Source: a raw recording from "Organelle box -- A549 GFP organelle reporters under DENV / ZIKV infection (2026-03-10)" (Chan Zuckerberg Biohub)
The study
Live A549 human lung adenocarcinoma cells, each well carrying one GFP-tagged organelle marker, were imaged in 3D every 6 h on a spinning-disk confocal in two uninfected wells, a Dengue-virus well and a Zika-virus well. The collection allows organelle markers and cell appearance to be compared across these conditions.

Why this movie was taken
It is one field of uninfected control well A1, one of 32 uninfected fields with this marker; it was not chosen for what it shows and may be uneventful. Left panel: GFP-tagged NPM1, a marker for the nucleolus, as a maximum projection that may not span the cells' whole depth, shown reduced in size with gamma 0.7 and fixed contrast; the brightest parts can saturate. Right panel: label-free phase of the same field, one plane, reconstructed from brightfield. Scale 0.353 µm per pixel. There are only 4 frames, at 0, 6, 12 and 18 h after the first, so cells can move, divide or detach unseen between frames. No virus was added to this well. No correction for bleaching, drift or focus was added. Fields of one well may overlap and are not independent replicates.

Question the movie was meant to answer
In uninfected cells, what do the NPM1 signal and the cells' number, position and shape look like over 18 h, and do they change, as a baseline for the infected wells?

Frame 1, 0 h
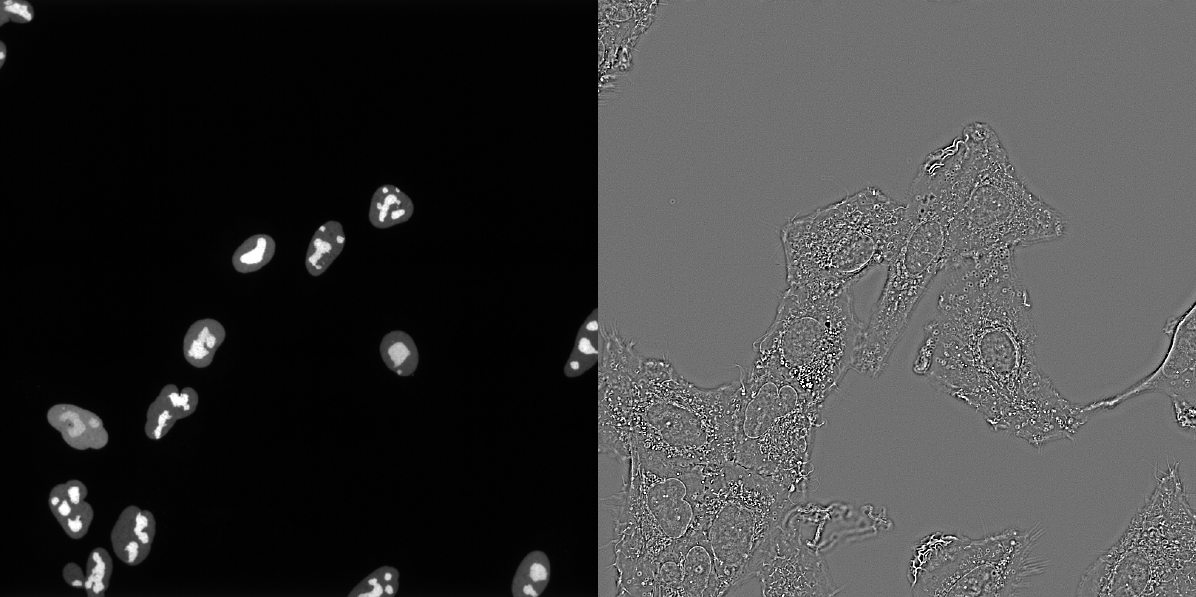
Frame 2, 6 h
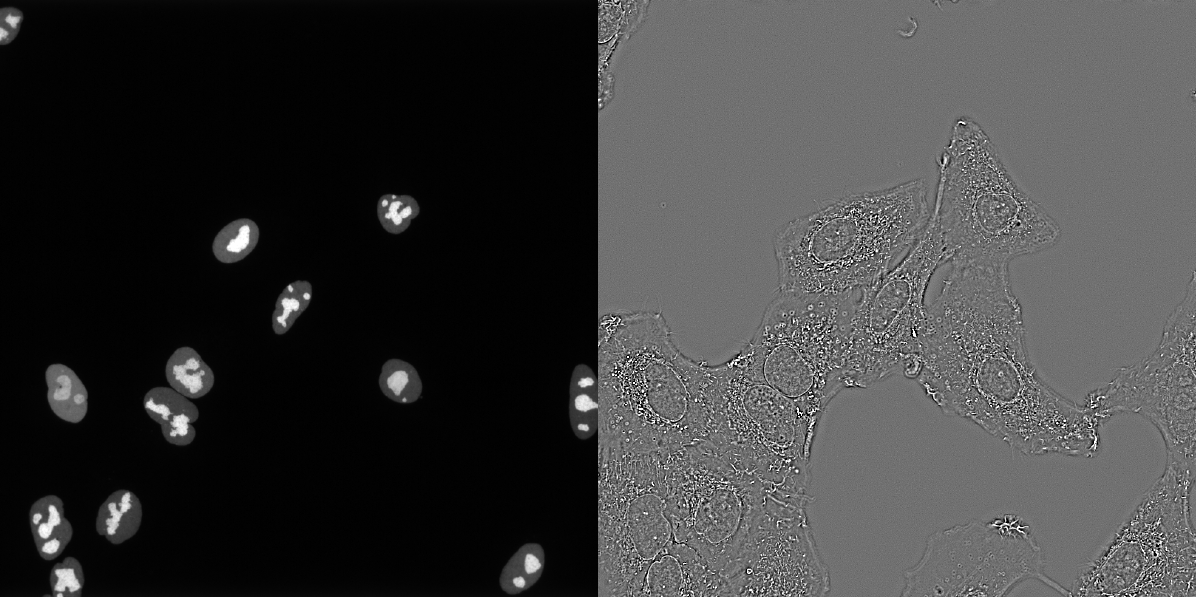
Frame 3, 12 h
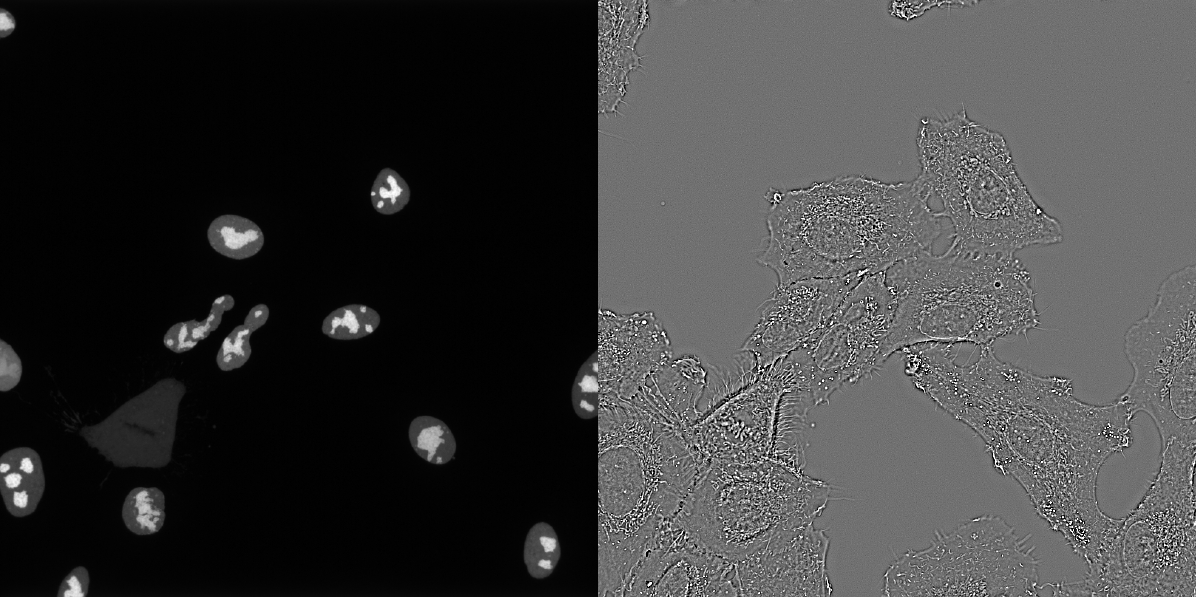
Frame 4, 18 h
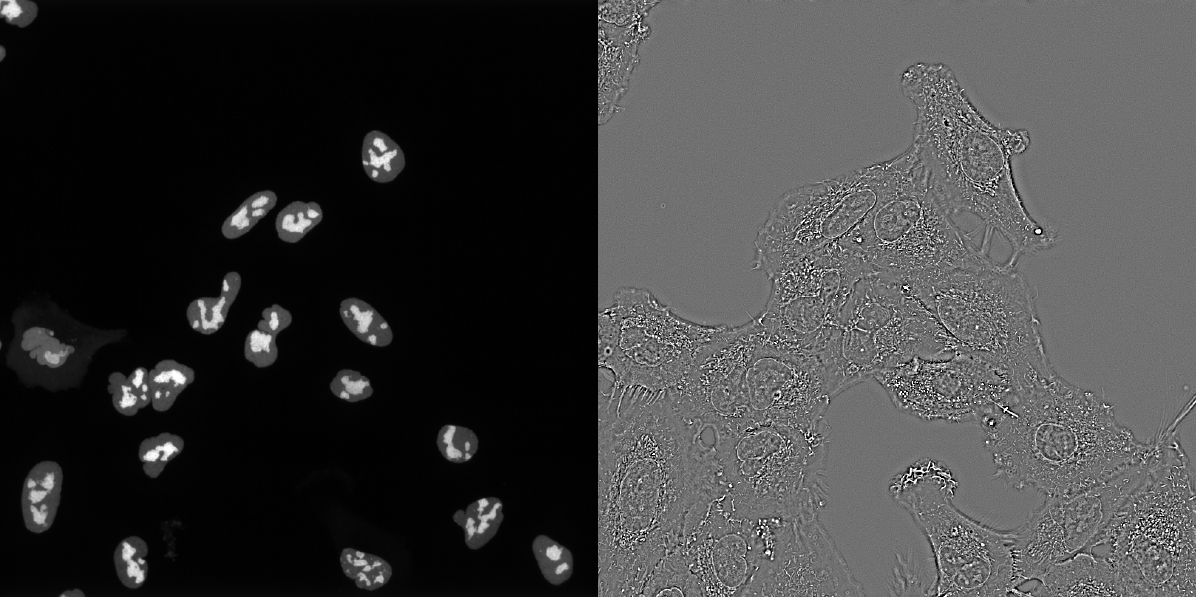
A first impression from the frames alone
Two hourglass nuclei are pinched in parallel, and in one the nucleolus runs into the neck. Seen: at 12 h both nuclei have a large lobe and a small lobe joined by a neck. The small lobes point the same way, and nucleolar NPM1 lies in both lobes. In one nucleus the nucleolar string continues through or into the neck. Both remain pinched at 18 h. Inference: a chromatin bridge between sisters would be expected to draw their tails toward each other, so the parallel orientation weakens that idea unless the cells rotated. It favours a shared mechanical cause, such as an actomyosin or vimentin band, a common direction of migration, or inherited lamina weakness. Nucleolar material in a neck may show how a condensate bears nuclear constriction. Six-hour sampling cannot show whether the pinch is continuous or re-formed.

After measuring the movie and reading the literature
Two neighbouring waisted nuclei, ordinary in this dataset
Two neighbouring uninfected lung cancer cells, possibly newly divided sisters, have waisted nuclei with nucleolar material on both sides of the waist; single waisted nuclei also occur in four of five other movies, but their matching direction was not repeated.

What could not be tested comes first: no division was seen, there is no z-stack, and neither DNA, lamina nor cytoskeleton is labelled. The cause of the waists is therefore open.

What is seen is solid. Two neighbouring nuclei are waisted at both 12 and 18 h (2 of 2 nuclei, 2 of 2 frames). At 12 h the necks are about 4 um, between lobes 5-7 and 10-11 um wide. The neck opens clearly in one nucleus by 18 h; in the other it barely changes relative to the lobe. The tails agree in direction to about 20 degrees. Nucleolar NPM1 lies in both lobes; in the left nucleus it enters the thin segment, but no nucleolar body crosses the narrowest point. A maximum projection could disguise a fold or overlap, and even grey does not exclude that; the single-plane phase outline at 12 h makes it less likely.

The pair may be sisters. One division would balance the local count from 6 to 12 h, and each nucleus carries about three quarters of either candidate mother's NPM1, a drop larger than in seven other nuclei. But the two earlier nuclei also match each other, so they could be the same two cells, and close matching is not rare (2 of 28 pairs match as well in both measures). Nor is a waist a usual result of division here: none of 8 other newborn nuclei has one, and the small difference in convexity has p=0.046 with non-independent cells. I put recent division at about even odds.

The first reader's inference that parallel tails favour a shared mechanical cause is not established. Mirror-image sisters would give it, and so would chance (about 11%, before selection). In the two other neighbouring waisted pairs found, the tails are 63 and 119 degrees apart. No bridge thread is visible, but NPM1 would not show a thin DNA bridge.

Waisted or strongly lobed nuclei occur in 4 of 5 other movies, including the same well, so the shape is ordinary in these cultures. The nearest work opened is on vimentin-dependent dysmorphia in TGF-beta-treated A549 (PMC11647624) and NPM1 nucleoli in constricted nuclei (PMC11574006); lobed nuclei at mitotic exit are reported in perturbed cells (PMC4350100, PMC7072206). What remains new is one aligned pair. Its use is as a baseline caution: a lobed nucleus in an infected well is not by itself a sign of infection.

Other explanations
1. Vimentin or actomyosin band or other interphase indentation, with or without recent division (about 30%). For: perinuclear vimentin is needed for TGF-beta-induced dysmorphia in A549 (PMC11647624); a bilobed nucleus was already present in this island at 0 and 6 h before any observed division. Against: no cytoskeletal label; phase shows no clear band at the 12 h necks; one bright line crosses the right neck at 18 h, unidentified. 
2. The pair are the two 6 h nuclei, reshaped without division, and the mitotic cell moved in (a lineage alternative; about 25%, compatible with rival 1). Against: 25-28% NPM1 loss, outside the -7 to +23% of seven other nuclei; one of the two was smooth and oval at 6 h. 
3. Overlapping nuclei or folds (about 10%). The even projected grey does not exclude it; the phase outline at 12 h and persistence at 18 h argue against. 
4. Chromatin bridge (about 5%). No NPM1 thread in the corridor (mean 3.4-3.6, max 7 grey; far background 2.0-2.5), but NPM1 does not report DNA, so this is untested. 
5. Parallelism by chance: two random directed axes fall within 20 degrees about 11% of the time, and the pair was picked for it; 0 of 2 other waisted pairs are parallel. This is the simplest reading of the orientation.

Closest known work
Nearest: PMC11647624 (opened, passages): crumpled and lobulated nuclei in MDA-MB-231 and TGF-beta-treated A549, vimentin at the concave side; same kind of shape, same line, but fixed cells and no paired neighbours or nucleoli in the passages read. PMC11574006 (opened, passages): NPM1-mCherry nucleoli protrude, elongate, split and fuse while nuclei pass 2 um channels; same marker and behaviour, but imposed channels and MDA-MB-231. PMC4350100 (opened, passages): lobulated nuclei formed at mitotic exit in YB-1-depleted HeLa, reduced by low nocodazole; perturbed cells. PMC7072206 (opened, passages): post-mitotic doughnut nuclei around centrosome and Golgi with excess TPX2 in RPE-1; perturbed. PMC12528419 (abstract only): bridged daughter nuclei under tension. Left as new: only one untreated neighbouring pair with waists pointing the same way, which did not repeat.

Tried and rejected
Corrected on rechecking: an earlier claim of waists in 5 of 5 movies is 4 of 5; even grey was wrongly used against overlap, which a maximum projection cannot decide; 'non-dividing nuclei kept their signal' was too strong, as two lost 5 and 7%; and the newborn comparison had counted the target pair. Thread search: none seen, non-specific marker. Notch organelle cluster: inconclusive. DENV_14 pair at 0 h: looks rounder by 12-18 h by eye, but one stays mildly waisted and only one passed the neck test at 0 h. Automatic flags include touching pairs, vacuolated or multi-fragment nuclei and at least one intensity artefact (dim DENV_14 6 h), so movies were counted from the sheet, not raw flags. No infected-versus-control comparison is made.

